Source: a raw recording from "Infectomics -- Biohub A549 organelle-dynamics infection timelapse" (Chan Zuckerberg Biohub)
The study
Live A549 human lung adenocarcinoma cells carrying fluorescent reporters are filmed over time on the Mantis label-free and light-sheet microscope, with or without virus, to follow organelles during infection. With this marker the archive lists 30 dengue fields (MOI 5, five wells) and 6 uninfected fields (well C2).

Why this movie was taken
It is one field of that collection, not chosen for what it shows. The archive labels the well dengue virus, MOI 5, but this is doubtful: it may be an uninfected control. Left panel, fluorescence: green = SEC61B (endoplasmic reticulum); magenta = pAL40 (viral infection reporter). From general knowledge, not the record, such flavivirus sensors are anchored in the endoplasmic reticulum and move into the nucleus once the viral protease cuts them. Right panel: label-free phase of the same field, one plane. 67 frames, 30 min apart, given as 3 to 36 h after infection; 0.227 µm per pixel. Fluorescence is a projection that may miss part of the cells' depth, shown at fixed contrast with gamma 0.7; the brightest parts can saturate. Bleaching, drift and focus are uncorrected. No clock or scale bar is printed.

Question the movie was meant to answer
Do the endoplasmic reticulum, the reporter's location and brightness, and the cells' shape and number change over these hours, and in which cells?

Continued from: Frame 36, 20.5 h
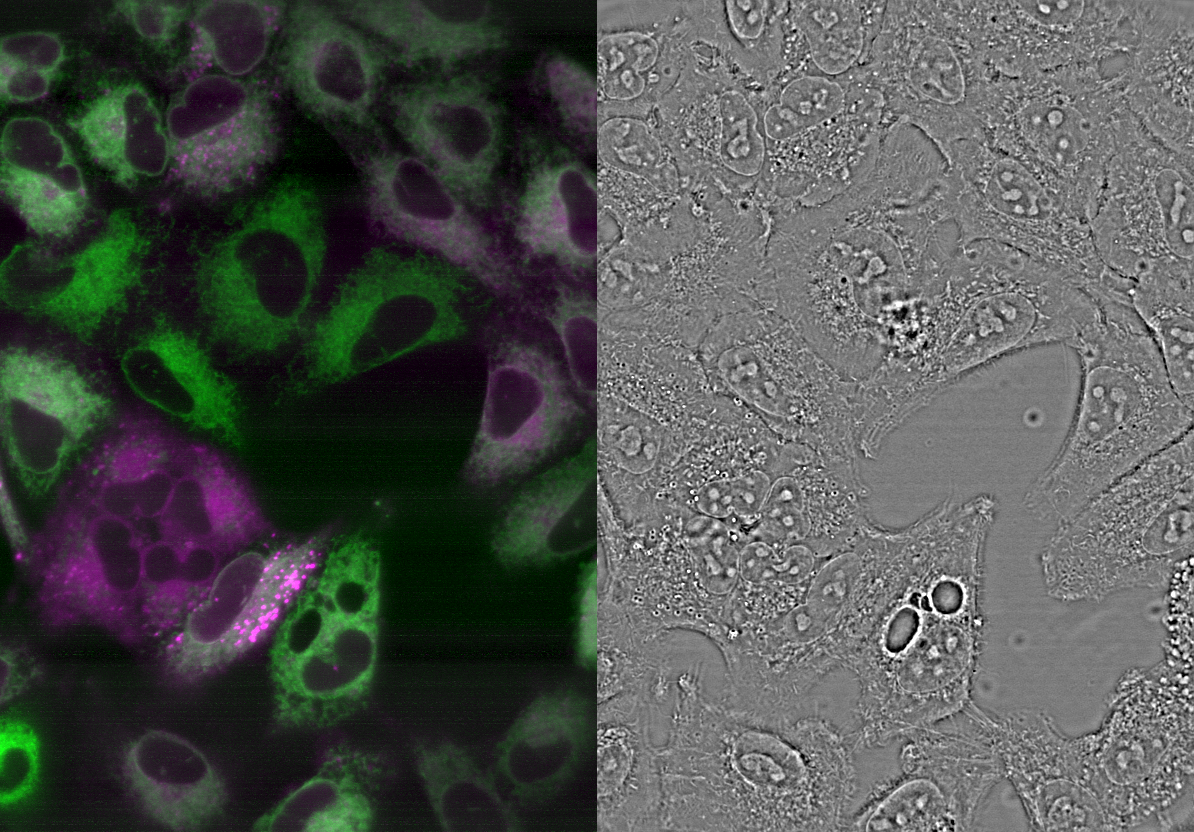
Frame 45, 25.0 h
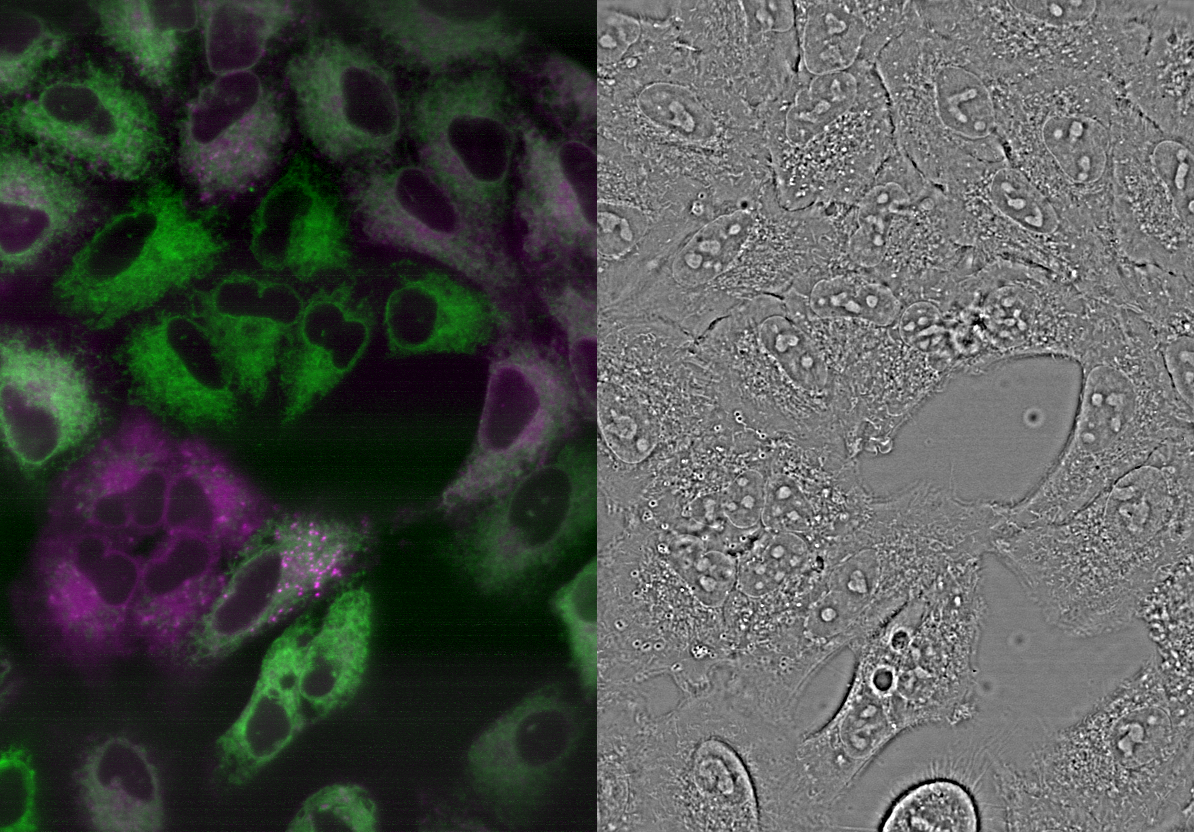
Three SEC61B-bright cells divide and a fourth rounds up, so proliferation continues without a cytopathic effect. The large cell above the gap-margin cell loses its nuclear shadow by 22.0 h while still spread, its ER filling the former nuclear area, and is two daughters by 23.0 h. The vacuolated wedge cell rounds with its vacuoles by 23.0 h and splits by 23.5 h; its daughters respread against each other with smaller vacuoles, so vacuolation was neither lethal nor a block to mitosis. The gap-margin cell's envelope folds inward at 23.5 h, probably in prophase; it is a sphere with a slit-like chromosome space at 24.0 h and two cells by 24.5 h, one with a bilobed nucleus at 25.0 h. The debris still lies on this pair. A SEC61B-bright cell cut off by the edge of the view is a dome-like rounded body at 25.0 h, probably in mitosis.

Lamellae from facing cells now meet, closing off the gap from the open channel.

A far-side cell's lobed nucleus smooths; the pAL40 haze it already had while lobed does not build up and fades slightly from 22.5 h. The cell beside the gap remains hazy. Neither nucleus clearly outshines its cytoplasm, and other nuclei, including the overloaded group's, stay dark, so I would follow these two without calling cleavage.

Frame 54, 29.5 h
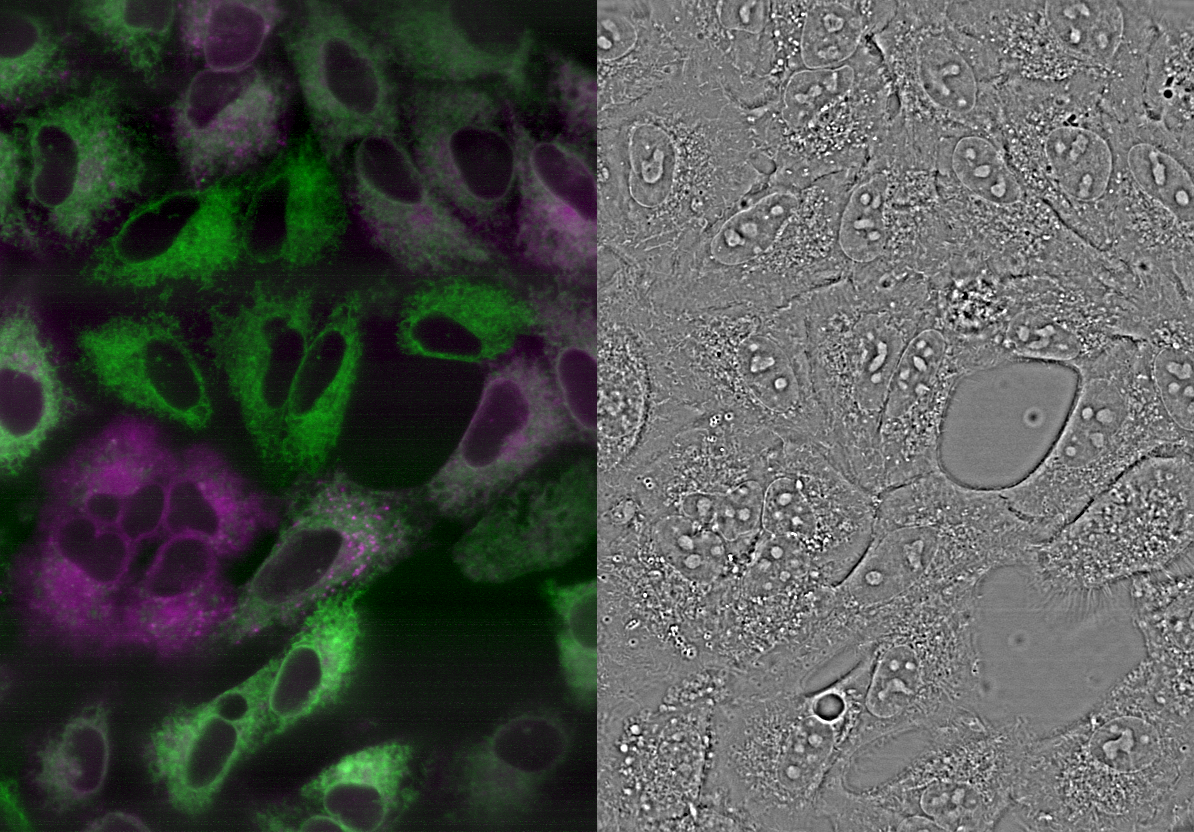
The layer keeps proliferating and closing its gap, still without a visible infection response. Lamellae extending beyond the ER shrink the enclosed opening from roughly 950 µm² at 25.0 h to about half that by 28.0 h, leaving a smooth margin; after that it stops closing. The SEC61B-bright cell rounded at the edge has respread by 25.5 h around a partitioned nucleus that becomes single, so it very probably divided with its sister out of view. Another cell at the edge, weak in SEC61B, still has its nucleus at 28.5 h, is a rounded body with ER wrapped around two clear centres at 29.0 h, and has a daughter respread around a rimmed nucleus by 29.5 h. The spread cell beneath the hazy-nucleus cell loses its nuclear shadow in the last half hour while drawing back on retraction fibres, probably entering mitosis, although overlying ER remains possible.

One gap-margin daughter settles against a daughter of the large SEC61B-bright cell, and their lobed nuclei become slender ovals lying side by side. The other gap-margin daughter stays above the opening, where its squared nucleus smooths into an oval. The debris stays between these cells without being taken up. The vacuolated daughters elongate with smooth nuclei, one persistent vacuole lying where they touch.

In the overloaded group, a small rounded nuclear compartment becomes distinct by 29.0 h, perhaps a lobe or micronucleus. Its nuclei stay dark, and the two hazy nuclei I was following do not build up beyond their cytoplasm, so pAL40 cleavage remains undetected.

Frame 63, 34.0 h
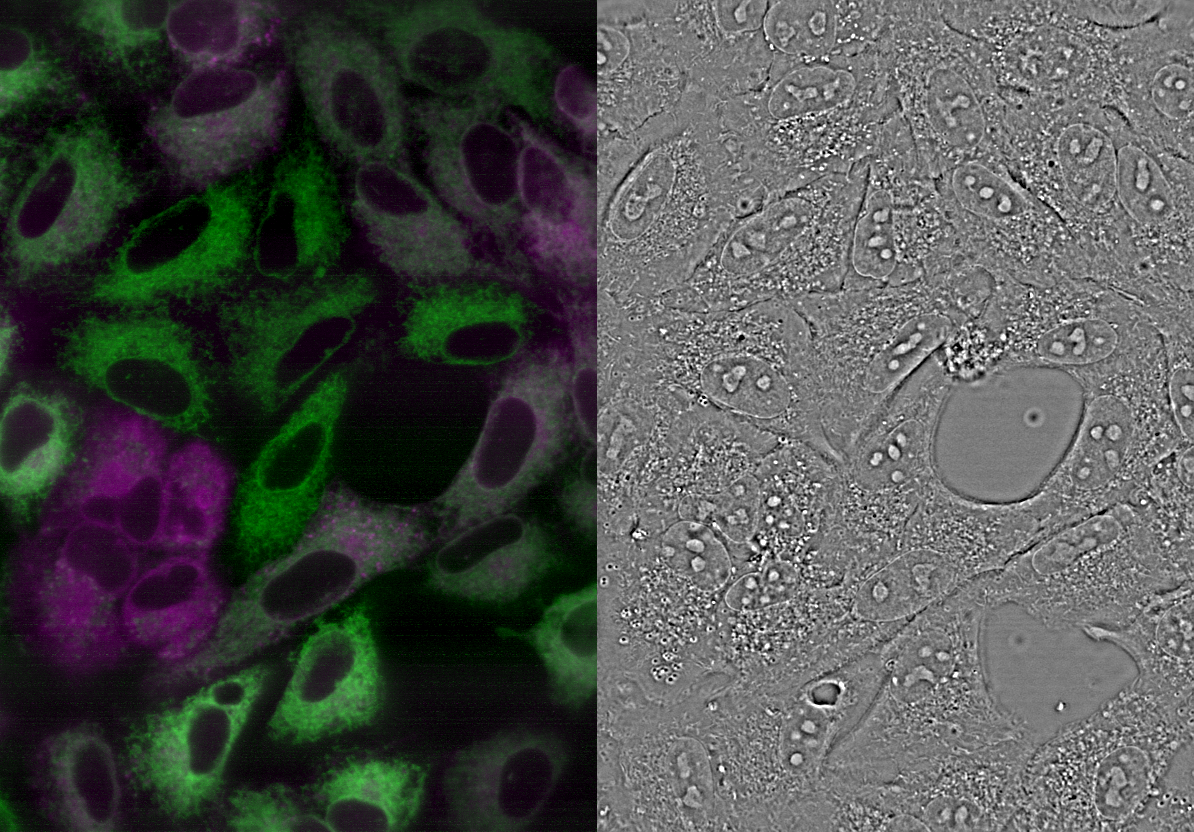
The layer still cycles, with no visible infection response. The spread cell that lost its nuclear shadow at 29.5 h divides: at 30.0 h it is a rounded, pinched body with ER wrapped around its clear centres, and by 30.5 h two cells replace it, each with a SEC61B-rimmed nucleus, the nearer one spreading again over the next hour. A cell cut off at the opposite edge rounds at 30.0 h with its ER in several compartments, then flattens by 31.0 h around a notched nucleus, also consistent with division.

The two cells with side-by-side nuclei part by 32.0 h, and the gap-margin daughter of the pair migrates toward the overloaded group. The vacuolated daughters also separate, and the vacuole goes with one of them, so it lay inside that cell. The enclosed opening widens again, from about 450 to 600 µm² by 30.5 h, then holds and rounds slightly. Closure has therefore reversed and stalled, perhaps because bordering cells draw their lamellae back or pull on the rim.

Clefts appear in the overloaded group and one cell compacts by 34.0 h, confirming touching cells rather than fusion. One nucleus there is crossed by pAL40 strands, probably envelope folds. The followed nuclei gain no pAL40, so cleavage remains undetected even this late, which would fit an uninfected well without proving it.

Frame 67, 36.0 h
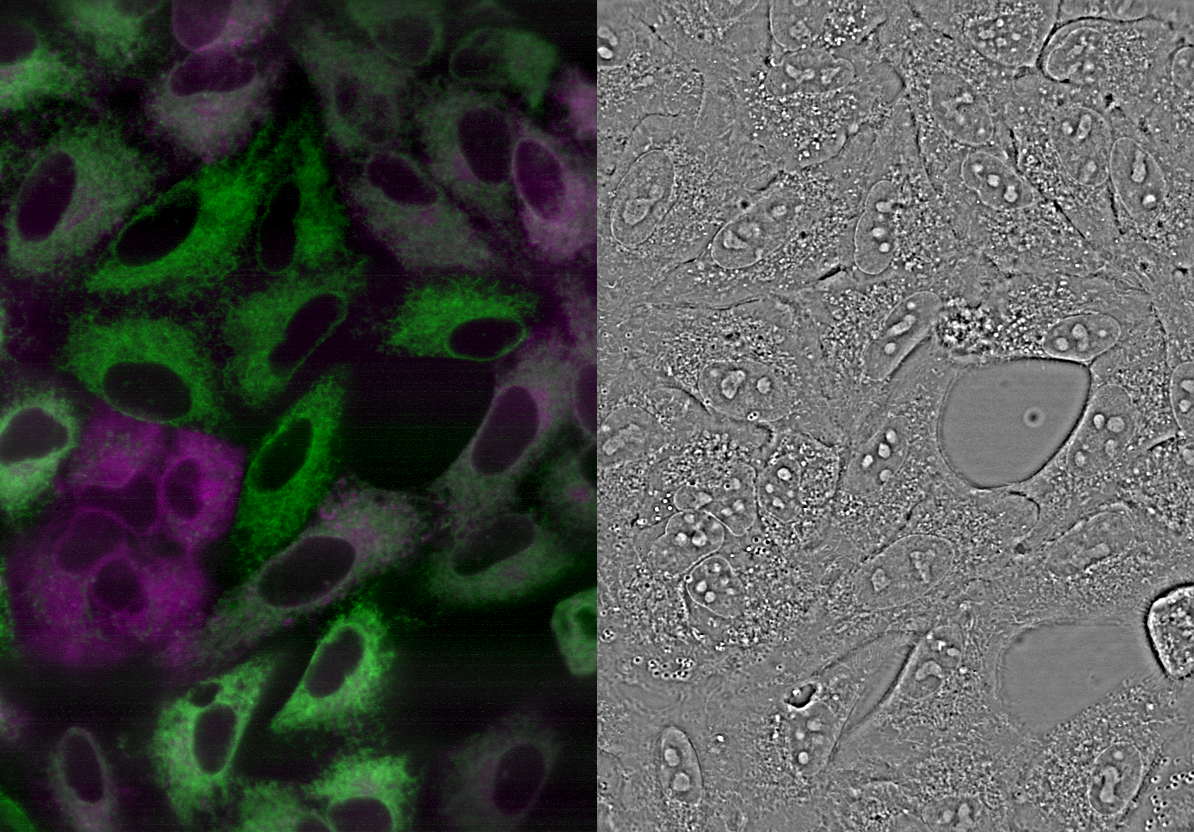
The layer is still proliferating at the final time point, with no visible infection response. At the far edge, a large, weakly SEC61B-positive cell loses its nuclear outline at 34.5 h, rounds by 35.0 h, and is two cells by 35.5 h, which respread around SEC61B-rimmed nuclei by 36.0 h, so it divided. A cell bordering the second opening rounds in the last half hour, its ER folded into compartments. Mitosis is likeliest, although death cannot be excluded without its outcome.

In the overloaded group, the clefts narrow and the compacted cell respreads against its SEC61B-bright neighbour, so that compaction was reversible. The inherited vacuole shrinks beside its nucleus, probably by losing fluid or fragmenting. The enclosed opening changes shape but barely closes.

pAL40 still leaves most nuclei darker than their cytoplasm. One hazy nucleus at the side comes close to its cytoplasm without clearly exceeding it. Cleavage therefore remains undetected through 36 h, as expected if uninfected, but weak or late infection is not excluded.

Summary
These A549 cells behave as a motile, proliferating epithelial layer whose ER is repeatedly reorganised for division and then restored. At 3 h SEC61B outlines tubules, perinuclear ER and nuclear envelope around open substrate. In mitosis the cells round on retraction fibres, and the ER withdraws from the chromosome region. Within about an hour, daughters usually have SEC61B-rimmed nuclei and start to respread. About two dozen divisions, some only probable, run from 3.5 to 36 h, with many between 7.5 and 18.5 h. Heavy pAL40 carriers divide too (12.5, 16.5 h). The "binucleate" cell was two touching cells, whose descendants remain grouped.

New nuclei are often lobed, then smooth over hours. One cell becomes vacuolated from about 15 h yet divides by 23.5 h. Facing lamellae enclose an opening by 25 h; it halves by 28 to 29 h, widens again by 30.5 h and then stays open. By 36 h the layer is nearly continuous. pAL40 stays mainly cytoplasmic while its signal and bright puncta fade. The dark remnant carried over the layer persists; no cell is clearly seen to die.

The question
The movie answers most of it. The ER changes reversibly with mitosis, spreading and vacuolation (7.5, 12.5, 20.5 h), but shows no lasting virus-like remodelling that I can detect. pAL40 does not accumulate convincingly in any nucleus: measurable nuclei hold about half the signal of the surrounding cytoplasm throughout, as in an uninfected field, and the haziest reach about equality. In fields from two other wells labelled dengue (D3, D4), the same reporter fills nuclei from about 10 h, outshines the cytoplasm several-fold by 17 to 20 h, and many cells then round, vacuolate or break up. A similar sensor entered nuclei from about 8 h in dengue infection [PMC9640912]. This field therefore behaves as uninfected, despite its label; weak or late infection is not excluded, and some cells barely express pAL40. Both pAL40 and SEC61B dim two- to threefold, as they do in uninfected cells, so bleaching, dilution by division and thinning are likelier causes than virus. Nuclei in view rise from about twenty to just over thirty by division, although migration across the field edges prevents an exact count.

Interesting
First, the vacuolated cell keeps large ER-excluding compartments through mitosis, and one daughter retains a shrinking vacuole at 36 h. They could be swollen endosomes or macropinosomes. Their persistence is clear, their identity is not. Dextran uptake with LAMP1 or RAB5 markers, plus PIKfyve perturbation, would test this.

Second, several post-mitotic nuclei are lobed or notched and later smooth, while small nuclear compartments persist in the overloaded group. Lobes may reflect incomplete merging of envelope during reassembly, and the small bodies may be micronuclei from missegregated chromosomes. I am fairly sure of the smoothing, unsure about micronuclei. Volumetric imaging with histone H2B and lamin markers would separate connected lobes from micronuclei.

Third, bright pAL40 puncta fall more than tenfold by 36 h, but those standing out from their local signal fall far less, so much of the loss is general dimming. Phase-visible granules become about a quarter denser from 6.5 to 36 h, with a similar rise in an uninfected field. The puncta could be lysosomal reporter being cleared or diluted, and the granules lysosomes or lipid droplets. Bleaching is a strong alternative, so my confidence is low. LysoTracker, a lipid dye, bafilomycin and reduced-exposure controls would test this.

